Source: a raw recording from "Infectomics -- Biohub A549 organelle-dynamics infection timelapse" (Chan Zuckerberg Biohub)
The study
Live A549 human lung adenocarcinoma cells carrying fluorescent reporters are filmed over time, by light-sheet fluorescence and label-free imaging, to follow organelles with and without flavivirus infection. With this marker the archive holds 9 uninfected fields and 45 dengue fields (MOI 5).

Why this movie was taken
It is one of the uninfected control fields (no virus or vehicle added), for comparison with the dengue wells; it was not picked for any event. Left: fluorescence, green = TOMM20 (mitochondria), magenta = pAL40 (viral infection reporter). From general knowledge, not the record, such sensors are anchored in the endoplasmic reticulum and move into the nucleus once cut by viral protease. Right: label-free phase of the same field, one plane. 67 frames, 30 min apart, about 4 to 37 h after the other wells were infected; no clock is printed. 0.227 µm per pixel. Fluorescence is a projection that may not span the full cell depth, with gamma 0.7 and fixed contrast; bright parts can saturate. Bleaching, drift and focus are uncorrected. Fields of one well may overlap.

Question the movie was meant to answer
Without virus, how do the mitochondria, the reporter's distribution and the cells' shape and number behave over this period?

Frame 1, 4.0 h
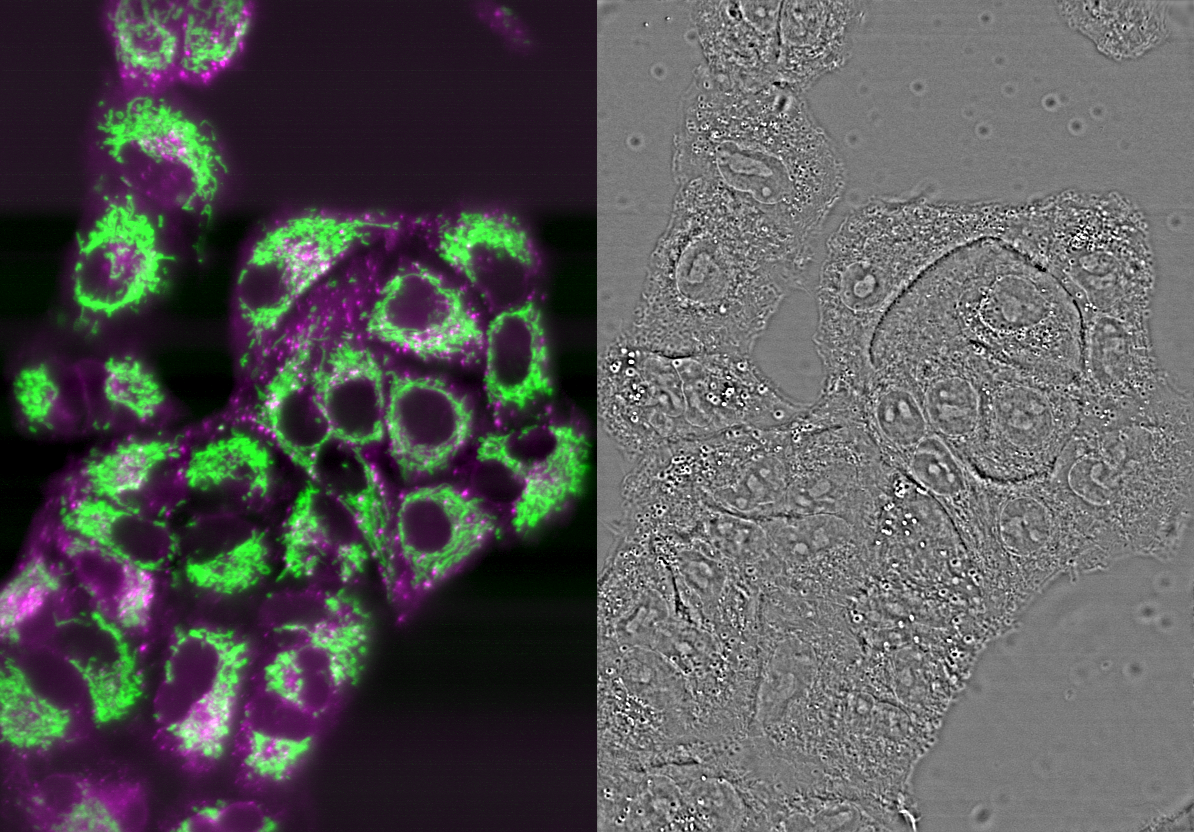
These are A549 cells, a lung adenocarcinoma line that grows as cohesive epithelial islands, spreading and dividing into whatever open substrate remains. TOMM20, a receptor of the outer-membrane import complex, outlines mitochondria, which normally fuse, divide and travel along microtubules. The pAL40 sensor is probably tethered to the ER until a viral protease cuts it and frees a fragment to enter the nucleus. With no virus here, the field tests whether growth, crowding or imaging alone can alter mitochondria or reporter location.

At 4 h the cells look healthy and interphase: they are flat and joined into an island with bare substrate around it, and phase shows intact nuclei with distinct nucleoli. Mitochondria form dense tubular networks, ringing the nucleus in some cells and massed to one side in others. Two facing mitochondrial crescents in the central-lower island could belong to recent daughters, though no division has been seen.

The reporter is excluded from most nuclei, as expected for uncut sensor. It lies in diffuse cytoplasm, juxtanuclear patches and scattered puncta; the puncta may be Golgi or endolysosomal pools rather than plain ER. Its level varies between cells, so position will be more informative than brightness. Some cells carry refractile vesicles, possibly lipid droplets or vacuoles, showing that such granularity occurs without infection.

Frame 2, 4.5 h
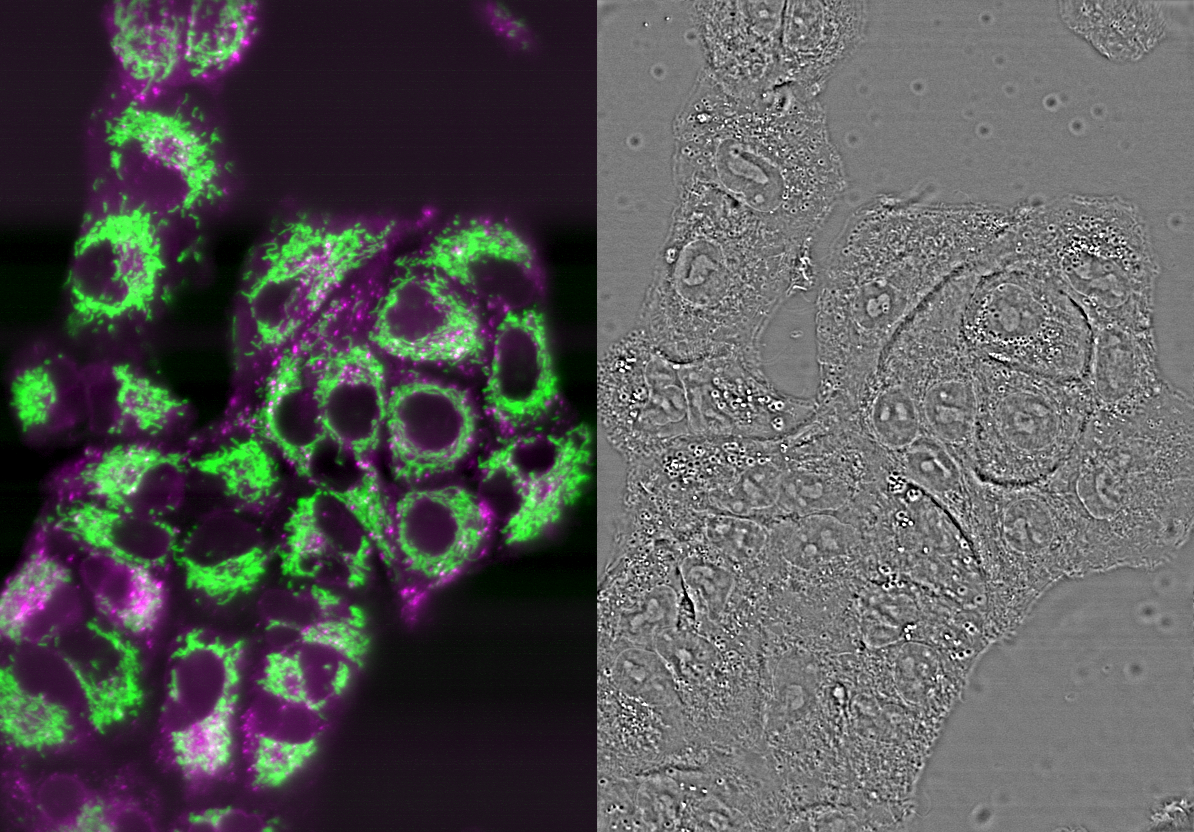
The island is rearranging without breaking apart: over half an hour neighbouring cells slide and reshape, and phase shows curved boundaries shifting around the central cells and a crumpled free margin on one cell beside the gap, probably ruffling or local retraction.

Mitochondria change layout within this motion. In the cell at the island's upper-left corner, the dense mass loosens and tubules extend further around the nucleus. Of the two facing crescents, one draws into a compact patch while the other stays curved, so their symmetry was transient; this neither proves nor excludes a sister pair. The networks remain tubular, which fits microtubule-based transport and changing cell shape better than stress-induced fragmentation.

Reporter puncta have shifted and look brighter along the narrow lower edge of the central cluster, probably through vesicle traffic or cell thickness there. Nuclei still exclude the sensor, and no cell has visibly rounded for mitosis.

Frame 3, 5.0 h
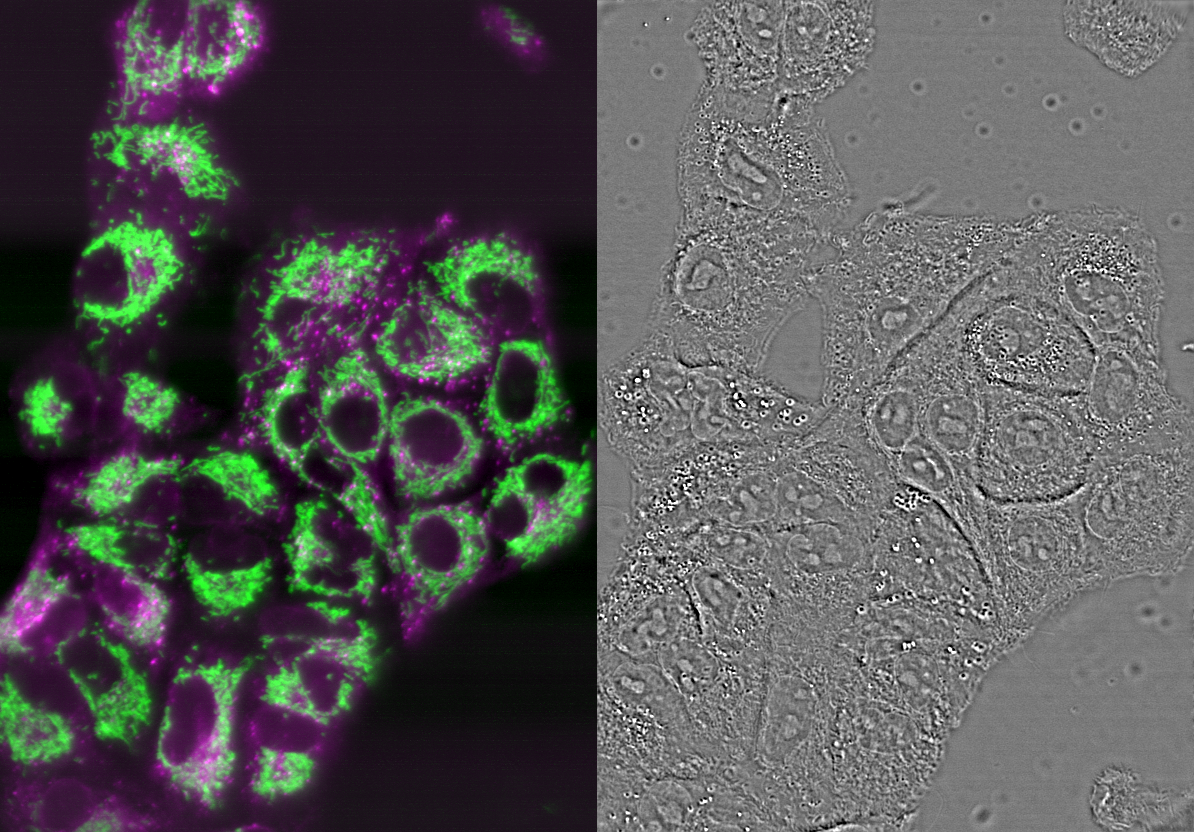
The island is closing a gap by spreading. In phase, the left-hand column cell whose free margin was crumpled now extends a flat lamella to the neighbouring cluster, turning the open inlet between them into a small enclosed hole. That margin was therefore probably ruffling, not lastingly retracting. Actin-driven protrusion is the likely engine, and whether junctions have formed cannot be told here. A separate small cell or fragment has also moved further into view at the lower right.

Mitochondria keep rearranging as tubules. The compacted patch has reopened into an arc, restoring the facing pair of crescents, so its compaction was reversible. In the upper central cell, tubules and reporter puncta now overlie part of the nuclear area, probably above or below the nucleus in this projection.

The reporter's bright lower edge has thinned into scattered puncta, consistent with moving vesicles or changing cell thickness. Most nuclei remain dark, giving no sign of cleavage, and no cell has rounded for division.

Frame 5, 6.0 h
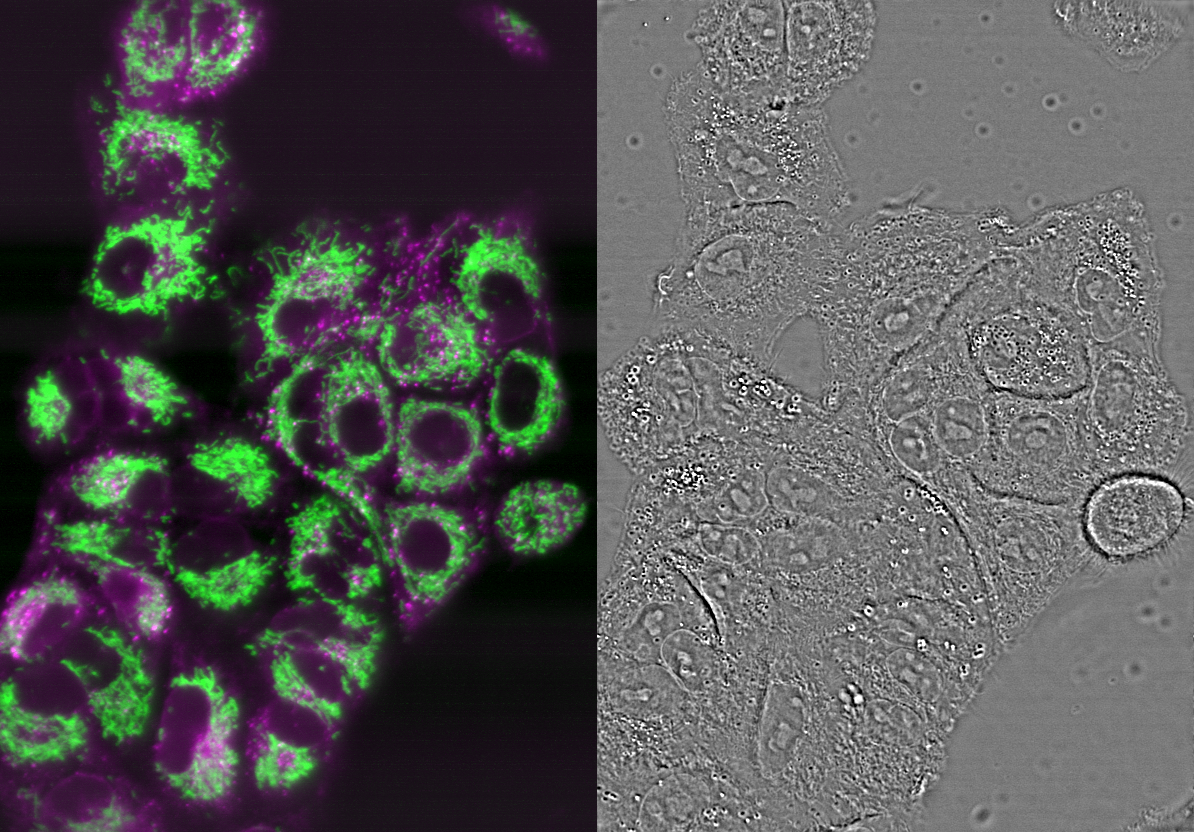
A cell at the island's right edge has probably entered mitosis, the first candidate division here. It was still flat at 5.5 h, with mitochondria bordering dark nuclear areas. By 6 h it is a refractile sphere with thin fibres still reaching the substrate, probably retraction fibres. In other cultured cells, such rounding comes from adhesion disassembly, cortical actomyosin tension and osmotic swelling. Neither chromosomes nor a metaphase plate can be resolved, so detachment or early death remains possible, but the cell shows no blebbing and its neighbours stay flat.

In the rounded cell, mitochondria now fill much of the projected area and mix with reporter puncta, hiding the former nuclear areas. Nuclear-envelope breakdown could allow this mixing, as could simple overlap in projection, so it is not evidence of reporter cleavage.

Elsewhere, the second cell down in the left-hand column has spread its mitochondria from a cap into a ring, and the enclosed hole is slightly narrower. Most interphase nuclei still exclude the reporter.

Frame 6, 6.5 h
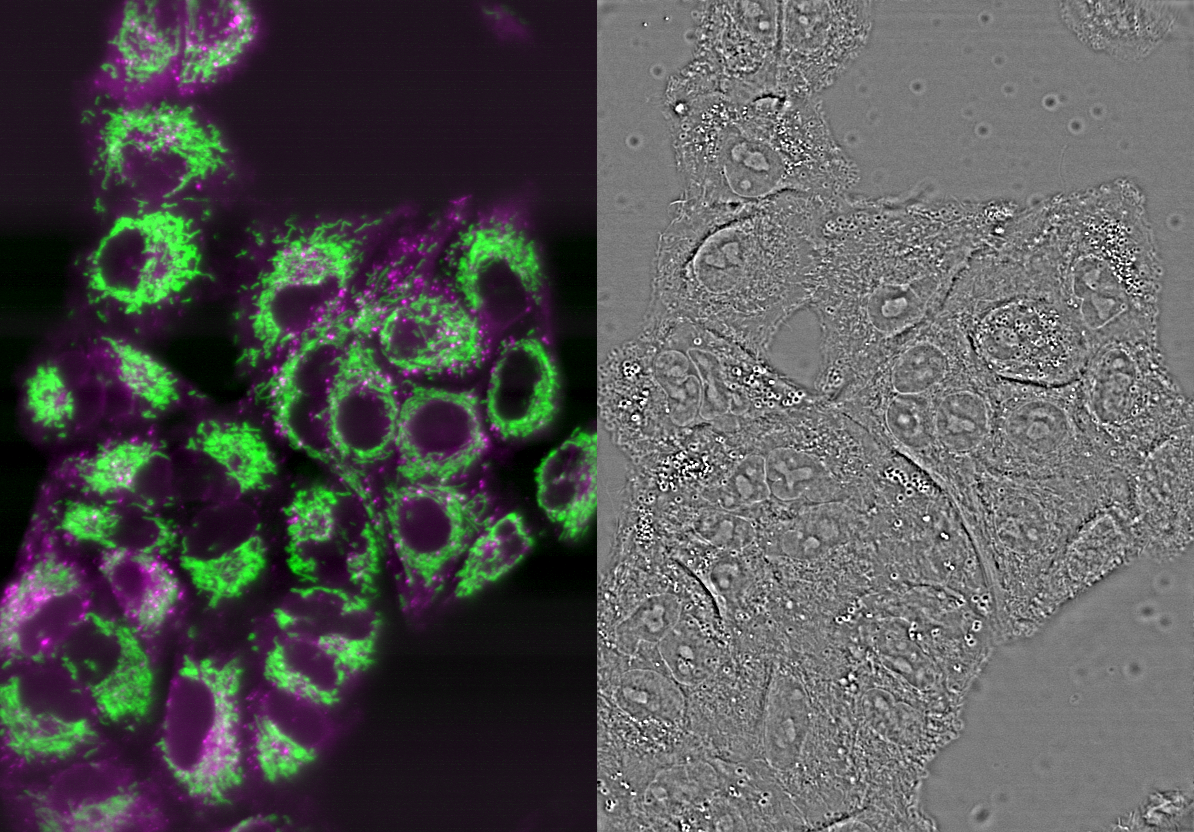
The cell that rounded up at the island's right edge has divided, so its rounding was mitotic and the detachment or death I kept open at 6 h can be dropped. Two smaller cells now lie apart in its place, one at the edge of view and one along the free margin. Anaphase, furrowing and the start of respreading all fell within this half hour. Phase shows that both have lost the refractile sphere shape and are flattening with ruffled edges, probably as actin protrusion and adhesions are rebuilt.

Each daughter inherited tubular mitochondria, which now border darker central areas, probably reforming nuclei. Reporter puncta went to both, with no clear nuclear accumulation, so the mixing at 6 h was probably a transient effect of mitosis rather than cleavage.

Elsewhere the island is little changed: networks stay tubular, the enclosed hole persists, and interphase nuclei still exclude the sensor.

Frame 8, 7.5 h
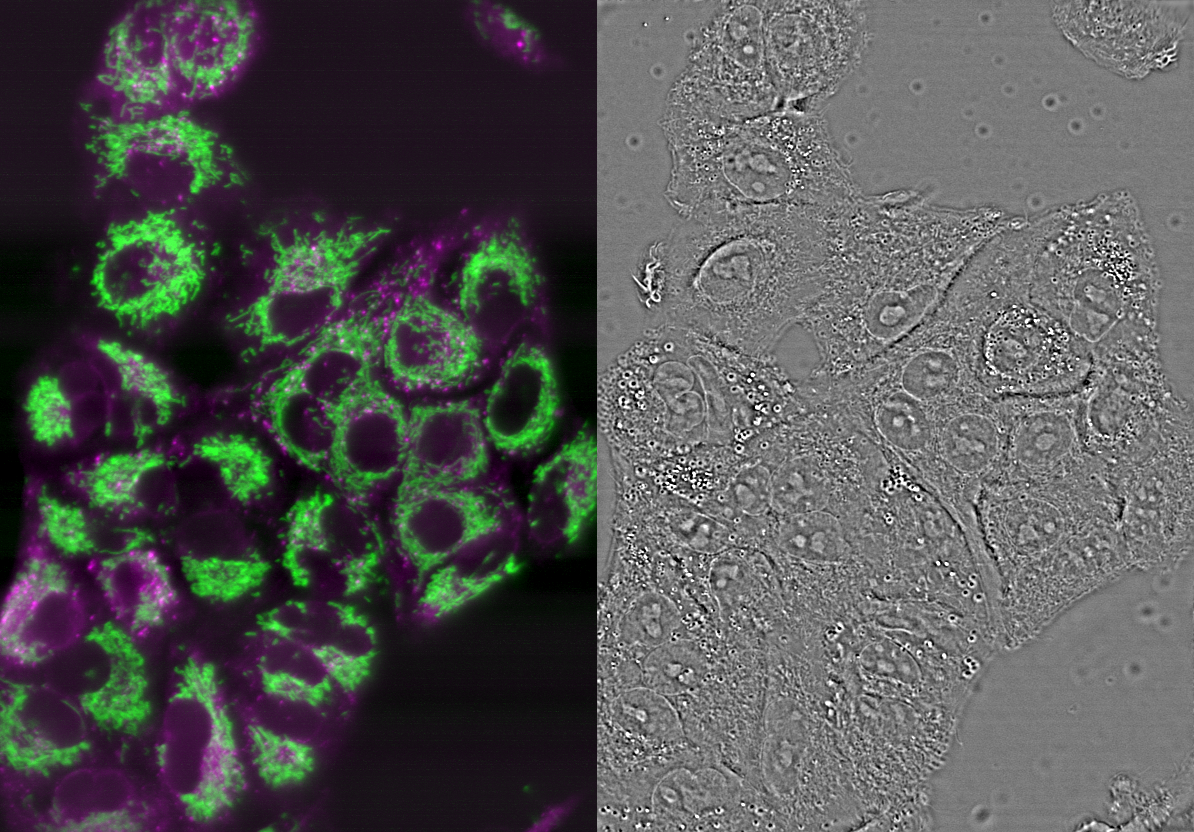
The two daughters are re-entering the sheet: within an hour of being seen apart they have flattened, and phase no longer sets them off with ruffled, refractile borders. The daughter along the free margin first drew its mitochondria out from a loose ring into a strip, which then thickened along the edge beside a dark, probably nuclear, area. Respreading adhesions and a rebuilt interphase microtubule array probably drive this, with mitochondria carried into the elongating cell. Neither daughter shows clear nuclear reporter, supporting the view that the mixing at 6 h was mitotic.

The island is also sealing itself. The enclosed hole has shrunk markedly, probably by lamellar crawling, although a contractile rim could contribute. The upper central cell now meets its neighbour along a long, straight border and extends tubules toward its outer tip, suggesting tension and stretching.

One of the facing crescents has settled into a dense cap against its nucleus. Networks remain tubular, so growth and remodelling alone have not fragmented them.

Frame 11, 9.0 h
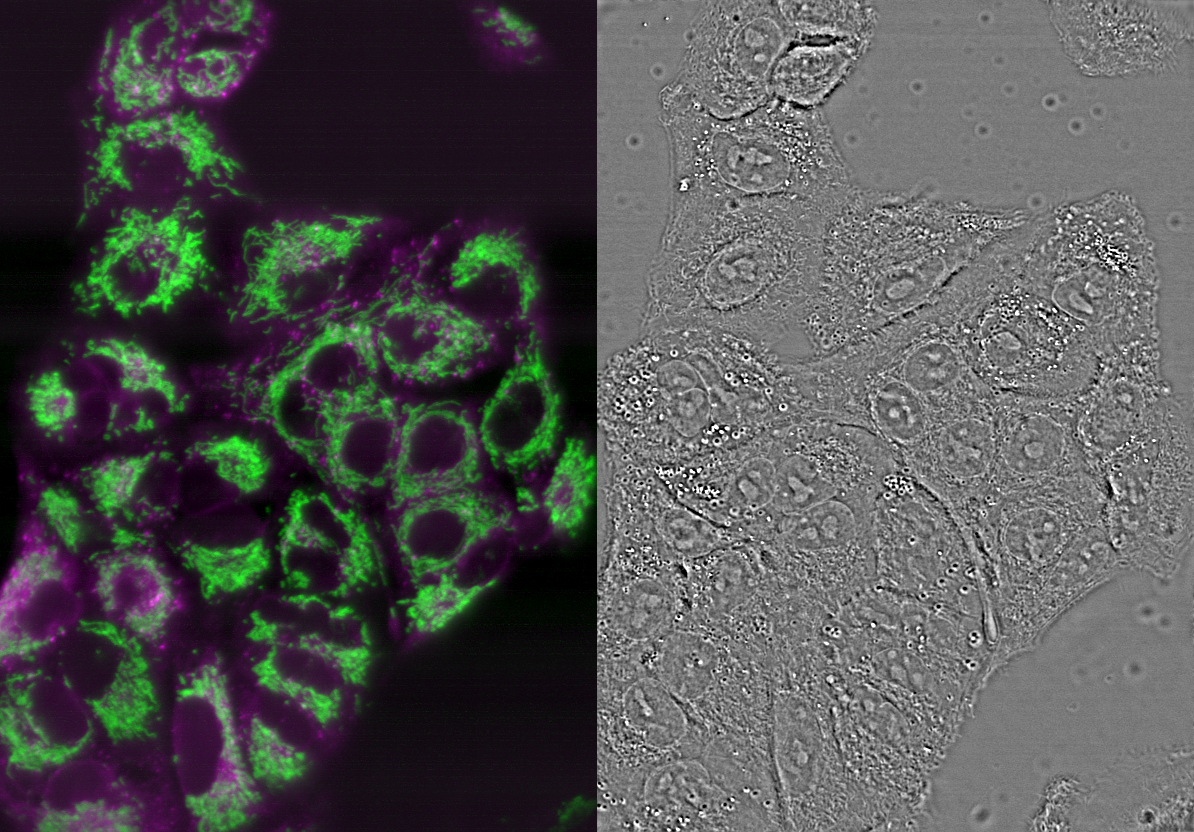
A second cell has divided, this time at the island's top, so the uninfected population is still proliferating. The right-hand cell of the top pair was rounded with a sharp border by 8 h. By 8.5 h two refractile bodies stood in its place, one partly out of view, and by 9 h the visible daughter was broadening while still sharply bordered from its sister. The first division moved just as quickly. Tubular mitochondria and reporter puncta are present in both daughters, and in the visible one they again overlap the cell centre, probably because it is still thick and compact; this is not evidence of cleavage.

The enclosed hole is still open, but it has shrunk to roughly 40 µm², about a quarter of its 5 h area, probably as thin lamellae advance from its rim. Next to it, the upper central cell spreads long tubules over and around its nucleus. Lower in the island, separate mitochondrial clumps have extended into a nearly continuous network around two dark, probably nuclear areas, suggesting redistribution along microtubules, perhaps with fusion. Most interphase nuclei still exclude the reporter.

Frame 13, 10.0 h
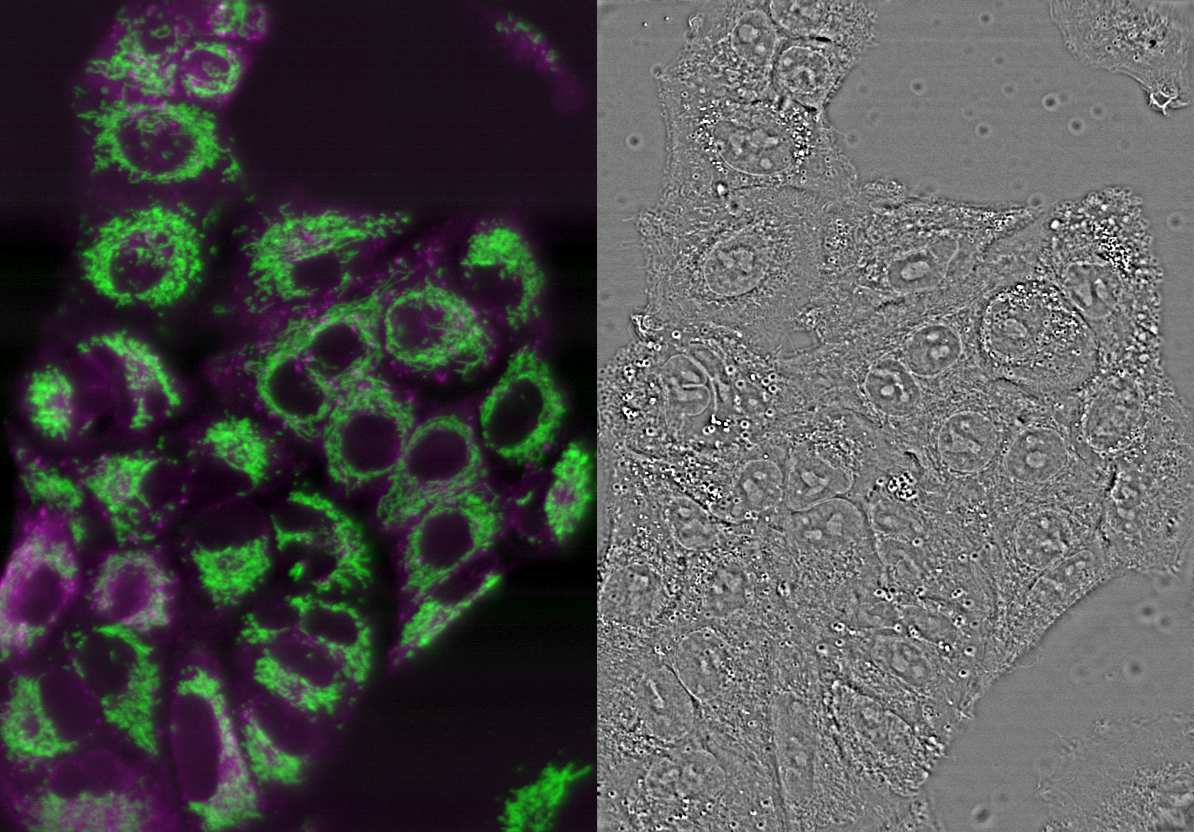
The second pair of daughters is returning to interphase. At the island's top, the refractile wall around the visible daughter fades within the hour and its nucleus, with nucleoli, shows clearly in phase. Its mitochondria now ring a darker centre without obvious nuclear reporter, supporting the idea that the overlap at 9 h came from a thick cell.

The sheet's internal borders are also relaxing: the long curved ridge beside the right-hand cluster persists at 9.5 h and is gone by 10 h, probably as a folded or overlapping margin flattened. The enclosed hole narrows to a small remnant. Next to the vanished ridge, one cell's mitochondrial loops open into a crescent, while in the left-hand column the broad cell just below the top pair closes its cap into a ring; the cell under it keeps the ring it already had.

In the upper right of the island, one cell has gained a sharp, circular outline and drawn its mitochondria and vesicles around a still visible nucleus. This could be early mitotic rounding or simply compaction. At lower right, a separate cell has crawled in behind a broad lamella.

